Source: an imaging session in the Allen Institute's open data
# Fast motion turns down most inhibitory neurons in the upper visual cortex of a mouse

A strong visual stimulus might be expected to recruit more inhibition in the visual cortex. In this mouse it mostly did the opposite. When high-contrast stripes swept quickly across the screen, four in five inhibitory neurons in the upper layers became less active. While the animal sat still, no contrast or speed of grating raised the typical cell above its level during a long interval of plain grey screen.

Running changed the picture, mainly when there was something to see. It lifted about four in five cells during slow gratings and gave no net lift in the long grey interval. The population was most active when the mouse ran while watching faint, slow stripes. Two minorities went their own way: a deeper group that fast motion excited, and a shallow band of cells that preferred rest.

## The cells and the experiment

Inhibitory interneurons release GABA and control when the surrounding excitatory cells fire. Other work divides them into families. Parvalbumin (PV) cells inhibit cell bodies, and somatostatin (SST) cells inhibit dendrites. VIP cells mainly inhibit SST cells, which inhibit them in return. Lamp5 cells, including the neurogliaform cells, are common near the surface, and Sncg cells form a small fifth family. Because interneurons inhibit each other, a stimulus that drives one family can quieten another.

Here the calcium indicator jGCaMP8s was targeted to all these families at once, in a six-month-old male mouse. A two-photon microscope followed 535 cells in primary visual cortex for 63 minutes, about 11 times a second. They lay in a column 400 µm wide, at eight depths from 38 to 312 µm, roughly layer 1 to the bottom of layer 2/3. The recording does not identify any cell's family. Activity is given as ΔF/F, the fractional rise in a cell's fluorescence above its baseline.

The mouse had no task. It watched 1,093 gratings drifting in eight directions, each shown for two seconds with one second of grey between. In a contrast series, stripes drifted at one cycle per second (1 Hz) with contrasts from 5 to 80%. In a speed series, contrast stayed at 80% and drift ranged from 1 to 15 Hz, or 25 to 375 degrees per second. Each series ran twice, with six minutes of grey at half-time. The mouse ran on its wheel for a third of the session, in 81 bouts, typically at about 60 cm/s.

The cells' responses place each grating 20 seconds after its logged time, and that timing is used here. The contrast and speed of each trial were inferred from the order of the condition numbers. The cells support that reading, since their fluorescence rippled at 1, 2 and 4 Hz on the expected trials.

## Fast gratings suppress four cells in five

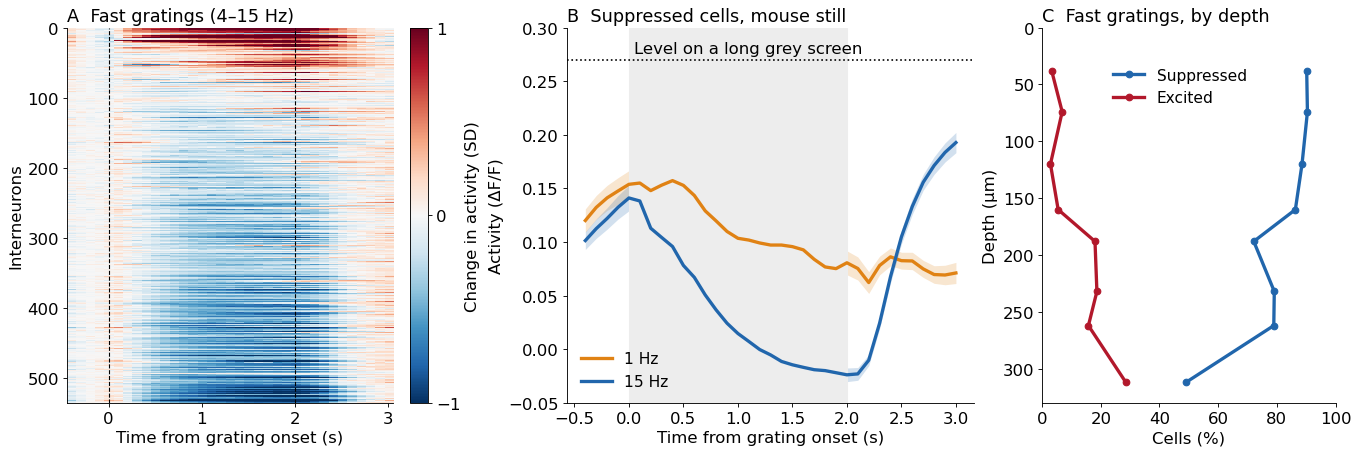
Gratings at 4 to 15 Hz suppressed 431 of the 535 cells (81%) and excited 64 (12%), relative to the moment before each grating (panel A). The fall began within about 0.2 seconds and was half complete by 0.6 seconds. It occurred for all eight directions. Running weakened it, from 88% of cells at rest to 60%.

Suppression spread with speed, from 19% of cells at 1 Hz to 37% at 2 Hz and 71% at 4 Hz. The effect of the slowest grating depended on what the mouse was doing. During running it excited 66% of cells and suppressed 6%. At rest it already suppressed more than it excited, 39% against 17%.

Of the cells suppressed in the first speed series, 98% fell again in the second, half an hour later. The fall was more than a return from high activity between gratings. At rest over 80% of cells also dropped below their level on the long grey screen, and 65% below their level on occasional trials with no grating. Nor did it come from neuropil, the mesh of fibres around each cell: 76% remained suppressed with that signal subtracted in full. A measure that tracks only fresh calcium events gave a lower figure, 51% suppressed against 25% excited, and by that measure suppression dominated only at rest.

The excited minority lay mostly deep (panel C). It made up 5% of cells down to 160 µm, 20% of those below, and 29% at the deepest level. Running more than doubled their response, and only about half were detectably excited at rest. Most of these cells (58%) preferred high contrast, against 14% of the whole population. They reached half their peak in 0.2 seconds for a slow grating. For fast gratings they took 0.5 to 0.8 seconds and were still climbing near the end of the stimulus.

Two mechanisms could produce this pattern. The deep minority may inhibit everyone else, as SST cells are known to do to other interneurons. Alternatively, fast gratings may withdraw the local excitation that keeps interneurons active. Mouse visual cortex behaves as an inhibition-stabilised network, in which extra drive to inhibitory cells can paradoxically lower their firing (Sanzeni and colleagues, 2020). One observation counts against the first account as the whole story. The deep cells were also well driven by slow gratings, which suppressed far less. The excitatory cells, which could settle the question, were not visible.

## At rest, the stronger suppression ends sooner

When a grating disappeared, the order of the responses reversed (panel B above). In the still mouse, a 15 Hz grating pushed the suppressed cells down to a ΔF/F of −0.02. One second after it ended they had climbed to 0.18. A 1 Hz grating of the same contrast lowered them only to 0.08, yet a second later they were still at 0.07. Both values fall short of their level on the long grey screen, 0.27. Fluorescence lags firing, however, and after the 15 Hz grating fresh calcium events briefly ran about 50% above their grey-screen level.

At rest, 63% of all cells were more active after an 8 or 15 Hz grating than after a 1 Hz grating, and 4% showed the reverse. The difference was nearly the same in both speed series. Slow decay of the indicator cannot explain it, because the two traces cross. During running the imbalance disappeared, with about a quarter of cells going each way.

These look like two different processes. Fast motion acts like a brake that lets go when the stimulus stops, perhaps with a rebound of local excitation. Slow, strong motion leaves an after-effect that outlasts the gap. Adaptation of the excitatory input, or slow GABA-B inhibition, are plausible guesses for its cause.

## Faint stripes recruit more cells than strong ones

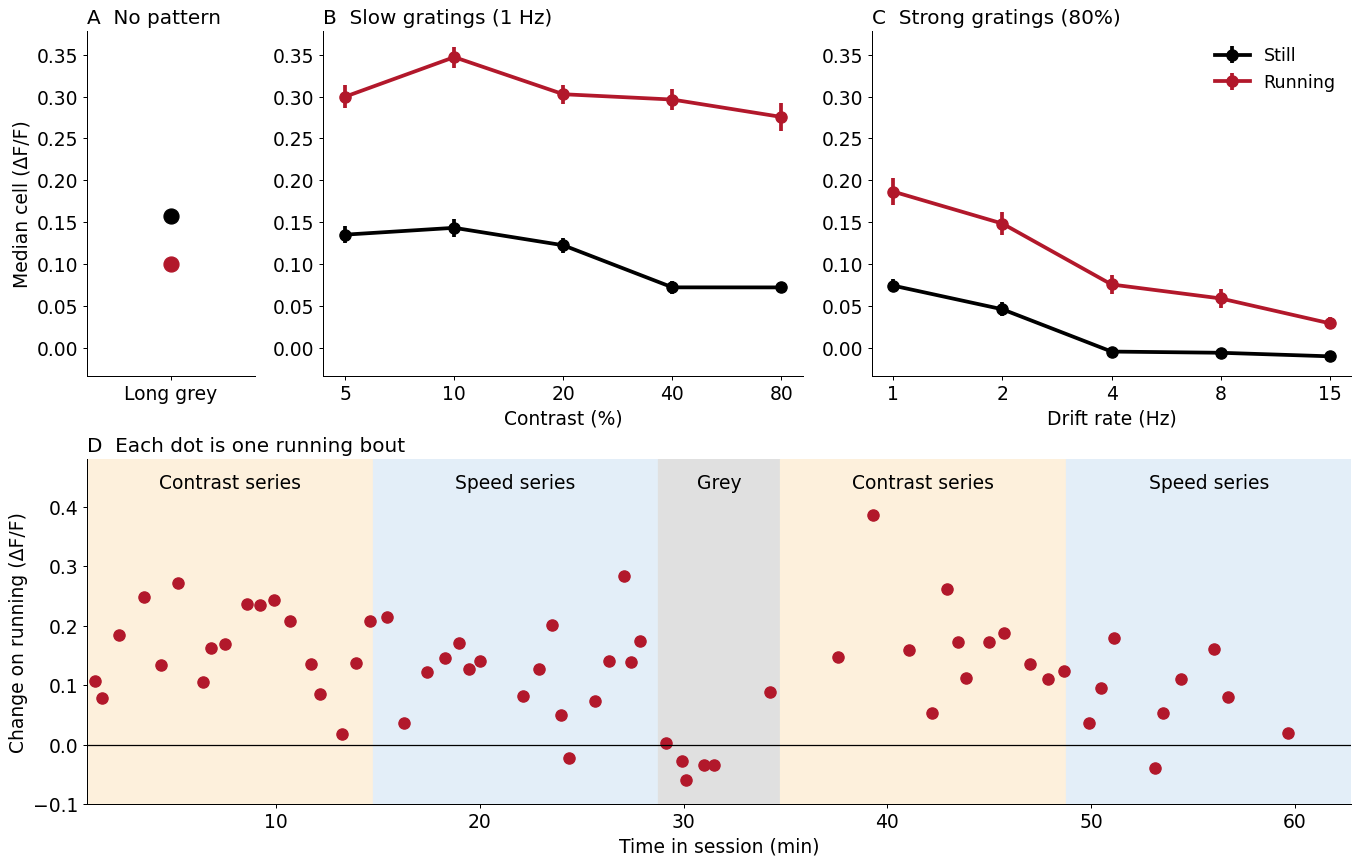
Among slow gratings, 68% of cells responded more to contrasts of 5 to 10% than to 40 to 80%, and only 14% preferred the strong ones. Each cell's preference was similar in the two contrast series (correlation 0.75). Low-contrast cells outnumbered high-contrast cells at every depth, and 90% of them were also suppressed by fast motion.

Part of the response to a faint grating was recovery from the previous stimulus. On 13 trials with no grating, mean activity crept up by about 0.025. Faint gratings raised it by about 0.08, so they added drive of their own.

At rest, the median cell sat at 0.16 on the long grey screen, 0.14 at 10% contrast and 0.07 at 80% (panels A and B). During running the same values were 0.10, 0.35 and 0.28. The preference for faint stripes was therefore clearest at rest, where it held for 72% of cells. It was detectable in 34% during running, when there were also fewer trials. Grey was not a fixed baseline, though: in the 20 seconds before the session's first grating, the median cell rested near zero.

Millman and colleagues (2020) found that low contrast drives VIP cells, while high contrast suppresses many of them and drives SST cells. They proposed that the two families' mutual inhibition boosts weak signals. That circuit probably contributes here. However, two-thirds of all interneurons is too large a share to be VIP cells alone. Their VIP cells also strongly favoured one direction, whereas this population rose for all eight. The preference for weak stimuli probably extends across several families, or is inherited from layer 2/3 excitatory cells, many of which favoured low contrast in the same study.

## Running lifts the population mainly when gratings are showing

Running significantly raised 85% of cells in the first contrast series and 77% in the second, and lowered 3% in each. The median cell gained 0.16 and 0.14. On the long grey screen between them, running raised 26% of cells and lowered 41%, and the median change was −0.03. The mouse ran just as fast on grey.

Single bouts show the same thing (panel D above). All 30 well-separated bouts in the contrast series lifted the population, while five of the six on the long grey screen left it flat or lower. The lift returned with the gratings, which argues against slow drift. Movement of the brain under the microscope should not depend on what the screen shows.

Fast motion also shrank the lift, even among gratings shuffled together within one series (panel C). In the first speed series running added 0.20 at 1 Hz and 0.06 at 15 Hz. In the second it added 0.08 and 0.04. The screen is not the only factor, as those smaller late values show. Activity also faded during some of the longest runs, once from 0.12 to 0.01 over two minutes at a steady speed.

The cells still registered running on grey. A readout trained during gratings correctly labelled all 84 grey-screen stretches as running or still. Cells that gained most during gratings tended to rise on grey, and those that gained least tended to fall.

Running may thus have two effects. One would shift activity from some interneurons to others, perhaps through acetylcholine or noradrenaline. The other would amplify visual drive to nearly all of them. Dependence on context is known: Pakan and colleagues (2016) found that SST cells largely lose their running response in darkness. But they saw no difference between grey and gratings for any of three interneuron families, so this mouse departs from their result.

The evidence is one six-minute period with 100 seconds of running. Pupil size was not available, and the mouse may have been unusually alert between those bouts. Indeed, the one bout that followed a long rest did give a modest lift, as did a run before the session's first grating. On the brief trials with no grating, mean activity was also 0.07 higher when the mouse ran.

## A shallow band of cells prefers rest

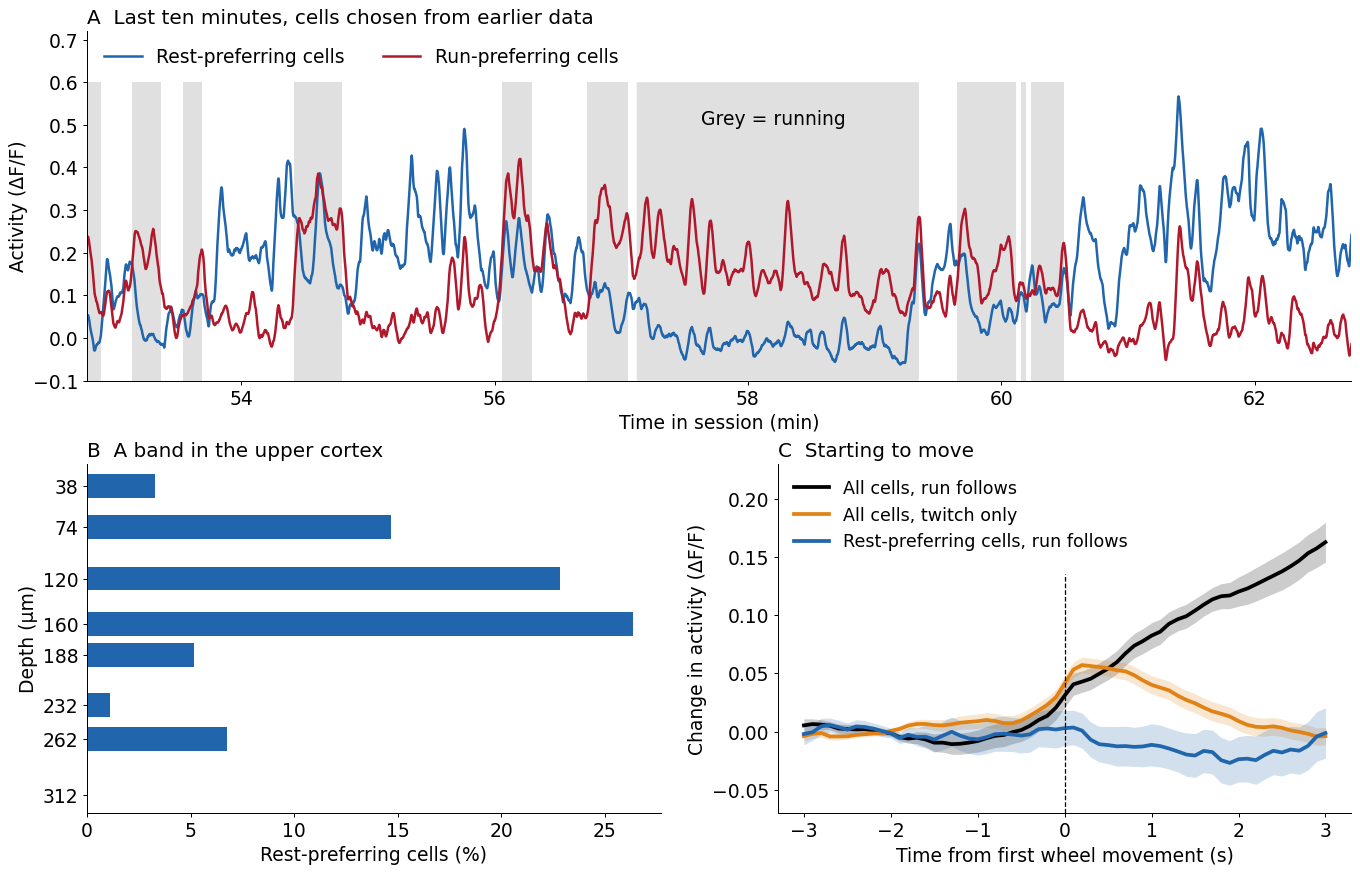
Fifty-nine cells were less active during running both on grey and in the first speed series. In the final speed series, 55 of them (93%) did the same again, compared with 19% of other cells. They stayed low through long runs and produced surges lasting seconds when the mouse sat still (panel A).

These 55 cells, a tenth of the population, were concentrated in depth (panel B). They made up 21% of cells between 74 and 160 µm and 3% elsewhere, placing them around the border of layer 1 and in upper layer 2/3. They also fluctuated together. With the mouse still and the average visual response removed, their correlation with each other was 0.37, against 0.20 with other cells at the same depths. It was still 0.33 for pairs more than 200 µm apart.

Their preference for rest had limits. In the first contrast series, 85% of them were at least slightly more active during running, and in the second about half. Slow gratings during running can apparently outweigh whatever holds them down.

A narrow depth range and strong shared activity suggest a cell type with a common input, or one linked by electrical synapses. Bugeon and colleagues (2022) identified several types that are most active in a still mouse, including a neurogliaform subtype and a superficial VIP type. Either could fit, but the match is a guess.

## Interneurons stir as movement begins, whether or not a run follows

Most runs opened with small shifts of the wheel. Across 46 runs that began from a motionless wheel, the population stood 0.03 above its earlier level at the very first movement (panel C above). Two to three seconds later it had gained 0.14, and 72% of cells had risen significantly. The rest-preferring cells did not join in.

The cells gave little advance warning. Fresh calcium events picked up about half a second before the wheel moved, but fluorescence in that half second exceeded that of a random still moment only 54% of the time, where chance is 50%. The 148 twitches that led to no run came with a similar initial rise, 0.04, which faded within about two seconds. The early signal therefore probably reflects arousal or a change of posture more than a decision to run. Whisking or other movements that the wheel missed could also have come first.

## Twenty cells report running, but direction takes hundreds

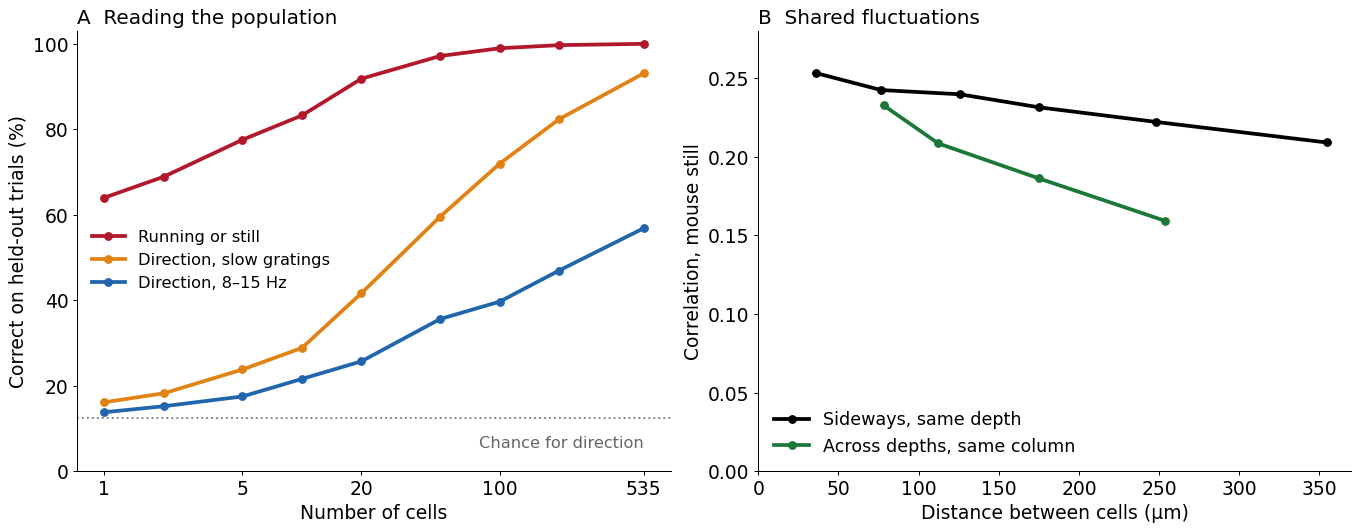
Twenty randomly chosen cells told running from rest on 92% of held-out trials, and 50 cells on 97% (panel A); always guessing rest would score about 60%. Direction of motion was spread more thinly. For slow, strong gratings, 70% of cells had a detectable preference, but direction explained only 5% of the median cell's trial-to-trial variance. Twenty cells identified the direction on 42% of trials, where chance is 12.5%. One hundred cells reached 72%, and all 535 reached 93%.

Of the 22 remaining errors, 18 confused a direction with its opposite, so the orientation of the stripes was almost never lost. Accuracy stayed at 90% after each cell's shared signal with its neuropil was removed. Cells excited by fast motion were especially informative: 40 of them read the direction of slow gratings on 74% of trials, against 52% for 40 suppressed cells. At 8 to 15 Hz the whole population managed only 57%.

Interneurons are generally thought to pool inputs from many differently tuned excitatory cells. Pooling would preserve anything those inputs share, such as behavioural state, and cancel most of their direction preferences. The small biases left over here were enough, in sum, to identify the stimulus.

## Depth separates cells more than sideways distance does

In the still mouse, neighbours less than 50 µm apart shared their fluctuations with a correlation of 0.25 (panel B above). Cells 250 µm apart at the same depth were nearly as alike, at 0.22. Cells the same distance apart vertically reached only 0.16. Some of that gap came from the noisier deepest level, but without it, widely separated depths still reached only 0.19.

Direction preferences were weakly clustered. The similarity of two cells' tuning fell from 0.17 for close neighbours to 0.05 beyond 300 µm, whereas a cell matched itself across the two halves of the session at 0.70. A much weaker trend between well-separated depths nearly vanished with the neuropil subtracted in full, so shared background light may contribute.

The interneurons therefore behave like broad, overlapping sheets. Layered inputs and a changing mixture of families with depth are the likely causes, consistent with the shallow rest-preferring band and the deep cells driven by fast motion.

## How far this goes

These results come from one column in one mouse. The focus drifted by about 8 to 14 µm over the hour, so comparisons among interleaved gratings are firmer than comparisons between early and late periods. Separate beams imaged the upper and lower four depths, which could sharpen the step that both minorities show between 160 and 188 µm. Calcium signals also give only an indirect view of firing, especially in fast-spiking cells, and a count of suppressed cells does not measure the inhibition that an excitatory cell receives. Within those limits, most interneurons here stayed active through a long interval with no pattern to look at. Strong, fast motion turned their activity down, above all at rest, and left a small, deeper group active.

